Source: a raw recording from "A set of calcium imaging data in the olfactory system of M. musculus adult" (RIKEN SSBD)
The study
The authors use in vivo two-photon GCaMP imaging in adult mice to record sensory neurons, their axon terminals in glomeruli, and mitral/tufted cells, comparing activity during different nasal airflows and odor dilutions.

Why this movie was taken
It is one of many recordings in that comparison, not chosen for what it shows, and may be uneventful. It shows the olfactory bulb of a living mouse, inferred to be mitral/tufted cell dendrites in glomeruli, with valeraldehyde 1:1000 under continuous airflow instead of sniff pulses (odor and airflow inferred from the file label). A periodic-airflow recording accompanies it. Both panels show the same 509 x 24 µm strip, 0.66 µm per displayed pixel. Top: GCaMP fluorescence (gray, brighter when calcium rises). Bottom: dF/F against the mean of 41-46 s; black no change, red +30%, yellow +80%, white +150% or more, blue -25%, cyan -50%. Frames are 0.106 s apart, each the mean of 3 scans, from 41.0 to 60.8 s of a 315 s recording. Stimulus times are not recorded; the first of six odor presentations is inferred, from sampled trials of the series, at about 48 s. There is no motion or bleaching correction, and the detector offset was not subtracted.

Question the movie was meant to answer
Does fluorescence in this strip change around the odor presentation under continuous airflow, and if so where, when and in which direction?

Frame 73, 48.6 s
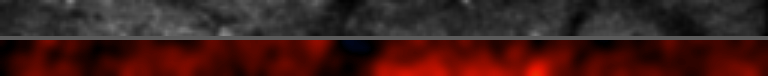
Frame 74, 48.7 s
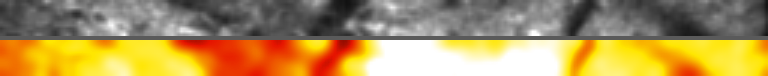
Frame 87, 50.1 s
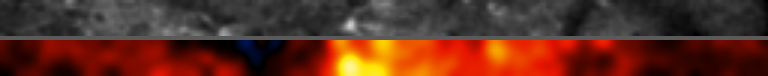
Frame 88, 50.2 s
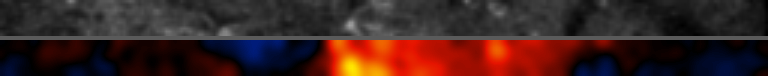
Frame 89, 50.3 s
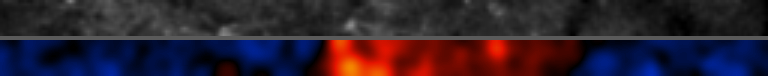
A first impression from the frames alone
Odor burst splits into two peaks at about the sniff interval although airflow is continuous. Seen: peaks at 49.0-49.1 s and 49.6 s, separated by a loss of more than a third of the rise at 49.3 s. The notes report peaks at the same times under periodic airflow. Without sniff pulses, a steady odor would be expected to give a smoother response. Inference: either the bulb generates its own cycle of this length (excitation, recruited inhibition, renewed excitation), or the delivery device still pulses the odor. The first would be a circuit rhythm released by odor; the second would change how the continuous-flow condition is interpreted.

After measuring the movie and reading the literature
Smell response briefly dips midway through steady airflow
In one odor presentation to a mouse under steady nasal airflow, calcium signals across a strip of its olfactory bulb rose, fell by about 40% and rose again about half a second later, and one presentation under pulsed airflow showed a shallower fall at the same moment; whether the brain circuit or the odor device made the dip cannot be told from these two movies.

The tests that would decide the cause, a record of odor and pressure at the nose and the same stimulus imaged in sensory axons, do not exist for these files. What follows is one odor presentation in each of two movies.

Under continuous airflow the response really has two peaks. In 6 of 6 column groups fluorescence peaks near 49.0 s, loses 36-47% of its rise by 49.27 s and recovers by about 49.55 s, and 64 of 64 blocks dip. Blocks share light: even the darkest pixels dip, but subtracting their signal leaves a 36-59% dip in every group. Movement and clipping are too small. A detector gain drop is disfavoured by how loss scales, not excluded in this movie alone. Averaging three scans and smoothing cannot create a dip lasting several frames, but limit timing and exaggerate uniformity. The 20 s excerpt hides the other five presentations.

The link to the sniff interval is weak. The sniff period in the periodic movie is 0.600 s; the two odor peaks are 0.556 s apart under continuous flow and 0.481 s under periodic flow, with bootstrap ranges below 0.60 s that omit sampling error. The second periodic peak comes about 0.13 s before the clock predicts, although the first falls on it. The two recordings share odor timing: onset within 0.04 s, dip within 0.01 s. Continuous flow shows no clear sniff-frequency rhythm before odor; a weak one afterwards cannot be excluded.

Two causes stay close. A brief drop in odor or pressure would interrupt all glomeruli together in both airflow conditions, about 40%. Alternatively, strong excitation recruits inhibition and then resumes, 35%. For the circuit: an undershoot follows the burst, and under periodic flow the dip is shallower (13-45%), missing in 17 of 64 blocks and unrelated in depth to the continuous-flow dip, which a purely common stimulus does not predict. Against it: near-simultaneous dips in groups whose responses differ threefold, and a single cycle. Indicator saturation may explain the shallower dip. These percentages are judgement.

The nearest paper opened, PMC6597857, reports multiphasic mitral/tufted excitation, rare in sensory axons, after single inhalations. In rats, continuous odorless flow gave no slow rhythm (PMC3027679). What remains new is the strip-wide dip under nominally steady flow, and the probable source paper, which could not be opened, may already plot it.

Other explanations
1. Bulb circuit: excitation recruits inhibition, then renewed excitation (35%). For: mitral/tufted cells can give multiphasic excitation that is rare or absent in sensory axons (PMC6597857); an undershoot to about -0.6 follows the burst; uneven dip under periodic flow. Against: same 0.106 s frame in 6 of 6 groups in both movies; one dip, no third peak.

2. Device still pulses at the sniff period (10%). Against: no clear pre-odor rhythm under continuous flow; intervals 0.56 and 0.48 s rather than 0.60 s; in periodic flow the second peak is about 0.13 s ahead of the sniff clock. For: 0.556 is near 0.60; in periodic flow the first odor peak (49.04 s) falls on the clock's 49.05 s; response latency or indicator saturation could move the second peak; an odor valve that cycles only during delivery is not excluded.

3. Second peak from odor offset or valve closing (8%). Fits a pulse of about 0.5 s; no trace to test it.

4. Image artefact (7%): shared light cannot explain it; motion and clipping do not. A gain fault is disfavoured but not excluded in the main movie.

Shallower dip in periodic flow: indicator saturation (absolute peaks alike) or a sniff-related addition; unresolved. Depth there does not correlate with sniff amplitude (rho -0.21, p 0.25).

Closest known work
Nearest: PMC6597857 (opened): artificial inhalation with GCaMP in mouse; mitral/tufted responses can include multiphasic excitatory components, rare or absent in sensory neurons. Same: more than one excitatory phase in mitral/tufted cells. Differs: single inhalations, diverse between cells. What is left as new is only the strip-wide timing under nominally continuous flow, and its shared timing with periodic flow.
PMC3027679 (opened): rat; continuous deodorized flow gives no slow bulb rhythm, and mitral cells are said (citing earlier work) to fire continuously. Same: no clear rhythm before odor here. Differs: no odor in that test.
PMC13330860 (opened): human bulb theta separable from the slow sniff. Differs: species, method, many cycles versus one dip.
PMC8059884 (opened): glutamate input to mitral/tufted dendrites; 3.5% of pairs biphasic, meaning excitation plus suppression, over longer presentations.
PMC8578712 (opened): passages read show transients on a sustained signal at 2 Hz inhalation; no match.
PMC5179112 (abstract opening only): respiration gates mitral input; sniff-driven.

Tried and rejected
Clipping, motion, repeated frames, shared light and a uniform gain drop as full explanations. A hidden 1.67 Hz rhythm before odor in continuous flow: none clear. After odor, 1.67 Hz amplitude is 0.020-0.034 in five of six groups against medians of 0.008-0.013, and the strip mean has raised power near 1.7-1.8 Hz; maxima differ between groups, so this was not used, but it leaves a weak post-odor rhythm possible and counts mildly for a device or circuit rhythm. Decay into the dip is slower than final decay (0.33-0.48 s against 0.21-0.29 s), so drive seems reduced, not abolished, though this depends on the floor chosen. Dip depth between movies (rho -0.16, p 0.39) and against sniff amplitude or phase (p 0.25, 0.07): nothing significant.

